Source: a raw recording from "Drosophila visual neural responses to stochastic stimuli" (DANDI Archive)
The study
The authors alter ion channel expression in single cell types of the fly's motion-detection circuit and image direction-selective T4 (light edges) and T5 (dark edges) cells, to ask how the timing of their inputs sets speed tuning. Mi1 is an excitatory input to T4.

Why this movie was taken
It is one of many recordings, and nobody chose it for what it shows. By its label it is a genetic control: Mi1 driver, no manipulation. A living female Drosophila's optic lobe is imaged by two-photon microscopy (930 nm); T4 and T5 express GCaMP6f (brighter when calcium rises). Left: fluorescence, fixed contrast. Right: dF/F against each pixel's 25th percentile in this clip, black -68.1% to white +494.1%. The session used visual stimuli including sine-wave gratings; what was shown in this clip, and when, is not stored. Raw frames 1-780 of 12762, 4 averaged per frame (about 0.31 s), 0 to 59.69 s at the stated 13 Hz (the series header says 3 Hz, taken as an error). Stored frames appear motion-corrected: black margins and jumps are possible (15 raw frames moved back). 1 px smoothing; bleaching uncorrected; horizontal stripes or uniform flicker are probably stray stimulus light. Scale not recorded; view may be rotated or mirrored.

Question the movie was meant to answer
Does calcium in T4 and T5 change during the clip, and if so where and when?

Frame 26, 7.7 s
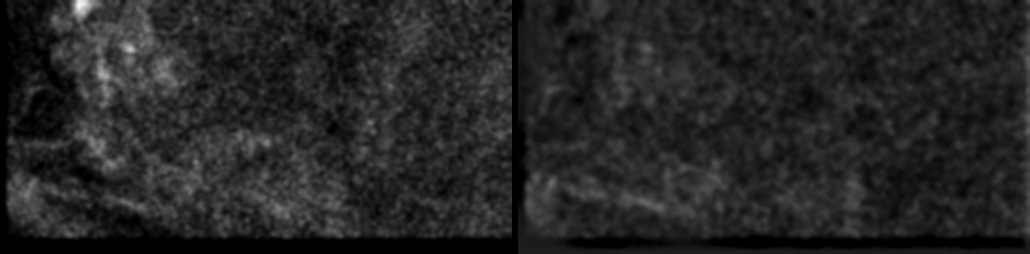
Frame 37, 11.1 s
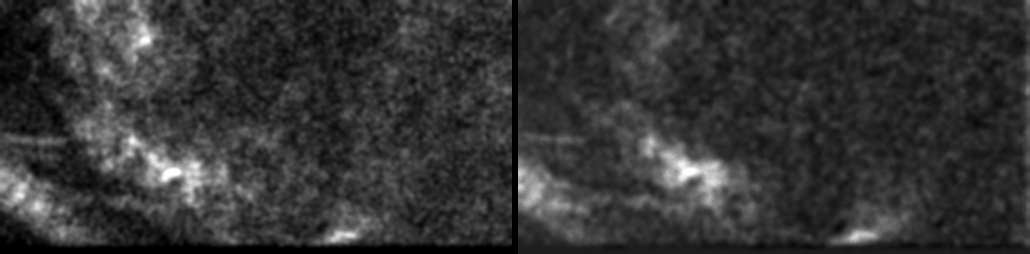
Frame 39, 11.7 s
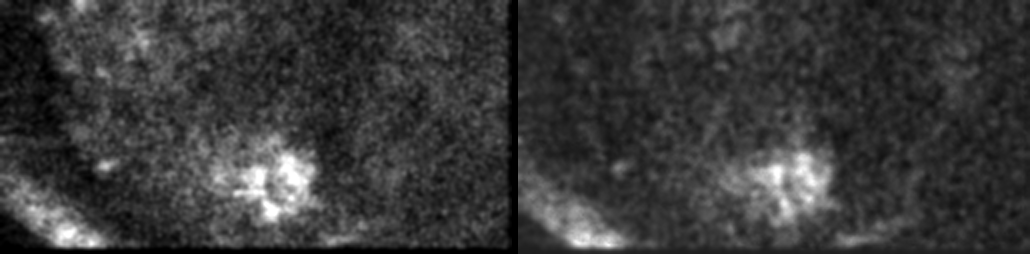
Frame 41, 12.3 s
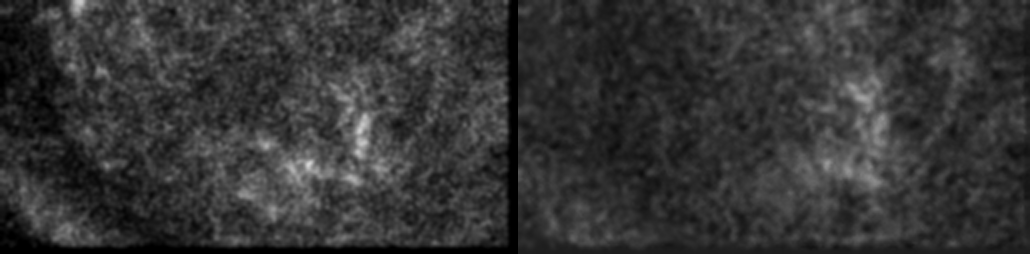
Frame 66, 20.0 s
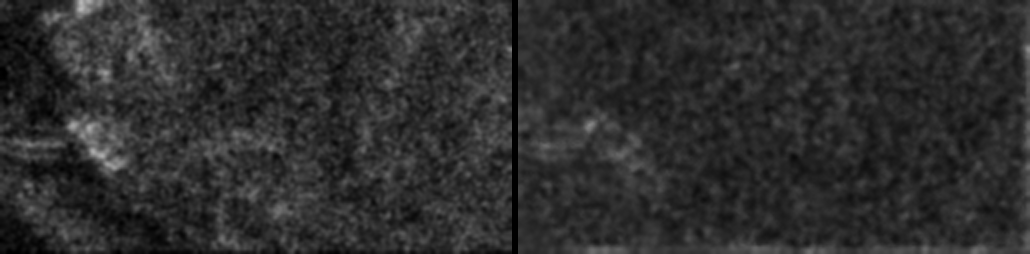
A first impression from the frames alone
A fibre bridging the gap is raised mainly when the neuropil across the gap is raised, and appears to lead the broad field. In dF/F an oblique fibre is visible at about 7.7-8.3, 11.1, 33.5-35.4, 56.0 and 57.8 s, each time with a raised neuropil across the gap. It is not evident in the dark-gap frames of the other two crossings (23.7, 46.8-47.7 s). At 7.7 s and 56.0 s the fibre and the neuropil across the gap are faintly up before the narrow far strip is strong (8.3, 57.8 s). The notes treated this fibre mainly as movement. If it is calcium, it could be T4 axons carrying dendritic signals from medulla toward lobula plate, seen in one plane. That anatomy is inference. The brain shifted at several of these times, so focus remains a serious alternative; 56.0 s, with little visible shift, is the cleanest case.

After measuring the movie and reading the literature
Thin fibre brightens with its end patch
In one fly's motion-detection circuit, a thin fibre crossing a dark gap brightened in four of four listed episodes, and in three of the four it matched the patch of tissue at its own end better than a patch further along; calcium in crossing nerve fibres is the likeliest cause, but movement in depth is untested and no consistent lead was seen.

T4 cells gather input in the innermost medulla and send axons across a chiasm to the lobula plate. The first reader saw a thin fibre in a dark gap brighten with the neuropil across it, apparently before the broad field.

First, what failed. The lead is not shown. The fibre precedes the upper far strip by 0.27-0.60 s in three episodes, but intervals for the lower strip and whole field include zero, and against the gap neuropil the order reverses. The 56.0 s frame is within noise. Depth movement could not be tested.

The brightening itself is there. After registration and flank subtraction it is raised in 4 of 4 episodes (120-172 units against 39 quiet) and not in 2 of 2 crossings where the gap neuropil is silent. It matches the patch at its own end better than the lower patch: partial +0.58 against -0.31, difference p 0.006. With registration margins added this becomes +0.44 against +0.03; it survives leaving out any episode, but within episodes holds in 3 of 4, E4 narrowly, and outside them coupling is weak (0.21). Frames with matched margins lack the fibre, least clearly in E1. At frame 38 it has fallen while its patch is still bright.

Could processing have made it? I used the fluorescence panel, not dF/F, so the percentile baseline is not the cause. Four-frame averaging and 1 px smoothing cannot make a separate ridge but blur order below 0.31 s. The stored motion correction could move the fibre and the black margins show it did work; margins explain 13% of variance. Display clipping touches at most 3.2% of gap-neuropil pixels at the peaks checked. The clip is 780 of 12762 raw frames, so repeats are few. A single optical plane leaves axial movement open.

In other flies 6 of 12 fibres covary positively with the band, in 2 of 3 testable movies; two go the other way, and patch specificity does not clearly repeat.

The best reading is calcium in one T4 neurite bundle, about 0.7. Cell type, axon or cell body fibre, cause and direction of flow are inference. Electron microscopy places T4 axons and cell body fibres in this chiasm (PMC6797552); terminals are routinely imaged. What is left as new is activity in a crossing bundle matched to one patch, in one fly. The source paper could not be opened. The result is modest and mostly expected.

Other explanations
1. Axial movement or focus bringing the fibre into plane (0.2 as main cause, more as a contributor). For: large shifts in E1 and near 34 s; contrast correlates 0.44 with the bottom margin, and static corner brightness correlates 0.32. Against: margins explain R2 0.13, near patch 0.50; near coupling holds with margins included (+0.44); image-match in static regions about zero (-0.04, -0.06), though 0.28 in the lower-left region. Depth itself was not measured.
2. Neuropil glow or blur (0.05). Against: flanks subtracted; silent at 46.8 s when the field is brightest; the better-matched patch is the more distant one.
3. Common stimulus timing without direct connection (0.25). For: an upper patch near x150, y40 and the upper strip also correlate; adding the strip lifts R2 from 0.50 to 0.55. The match within E3 is no better than for the lower patch.
4. T4 cell body fibre, or another labelled neurite, rather than axon: cannot be separated.
5. Conduction delay as the cause of a lead (under 0.05): conduction takes milliseconds (established knowledge) against 0.31 s frames, and no consistent lead exists.

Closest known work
Nearest opened: PMC6797552 (opened in part), EM of the second optic chiasm: T4 axons and cell body fibres run between medulla M10 and lobula plate, wandering between bundles. Same anatomy; no activity. Left as new: calcium-like change in one such bundle together with its end patch, in one fly.
PMC8769539 (opened in part): GCaMP6f in T4/T5 terminals, retinotopic; terminals only in passages read. PMC4978522 (opened in part): single T4 processes in lobula plate layer 3. PMC5582866 (opened in part) and PMC7069908 (review, opened in part): tuning in layers, computation on dendrites. PMC9474608: not opened. Searches for calcium along T4 axons gave no direct match; only openly licensed abstracts were searched.

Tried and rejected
Random-segment comparison (fibre z 4.2 against at most 3.3 in 120) is circular in part: the frames were chosen because the fibre looked bright, so it shows locality, not significance. Left half of the fibre (x50-95): no significant link with gap neuropil (rho 0.11, p 0.30). Whole-clip rank correlation with the far strip 0.13, p 0.25; entry fibres 0.09; terminals 0.05. Lag correlation equal at 0 and 1 frame (0.57). Controlling for flanks and shifts, the fibre relates negatively to entry terminals (-0.48). Excluded: frames 20-22 and 112, bad registration. In rec_15983322, H5 and H2 maps also light the frame edges, a sign of movement.

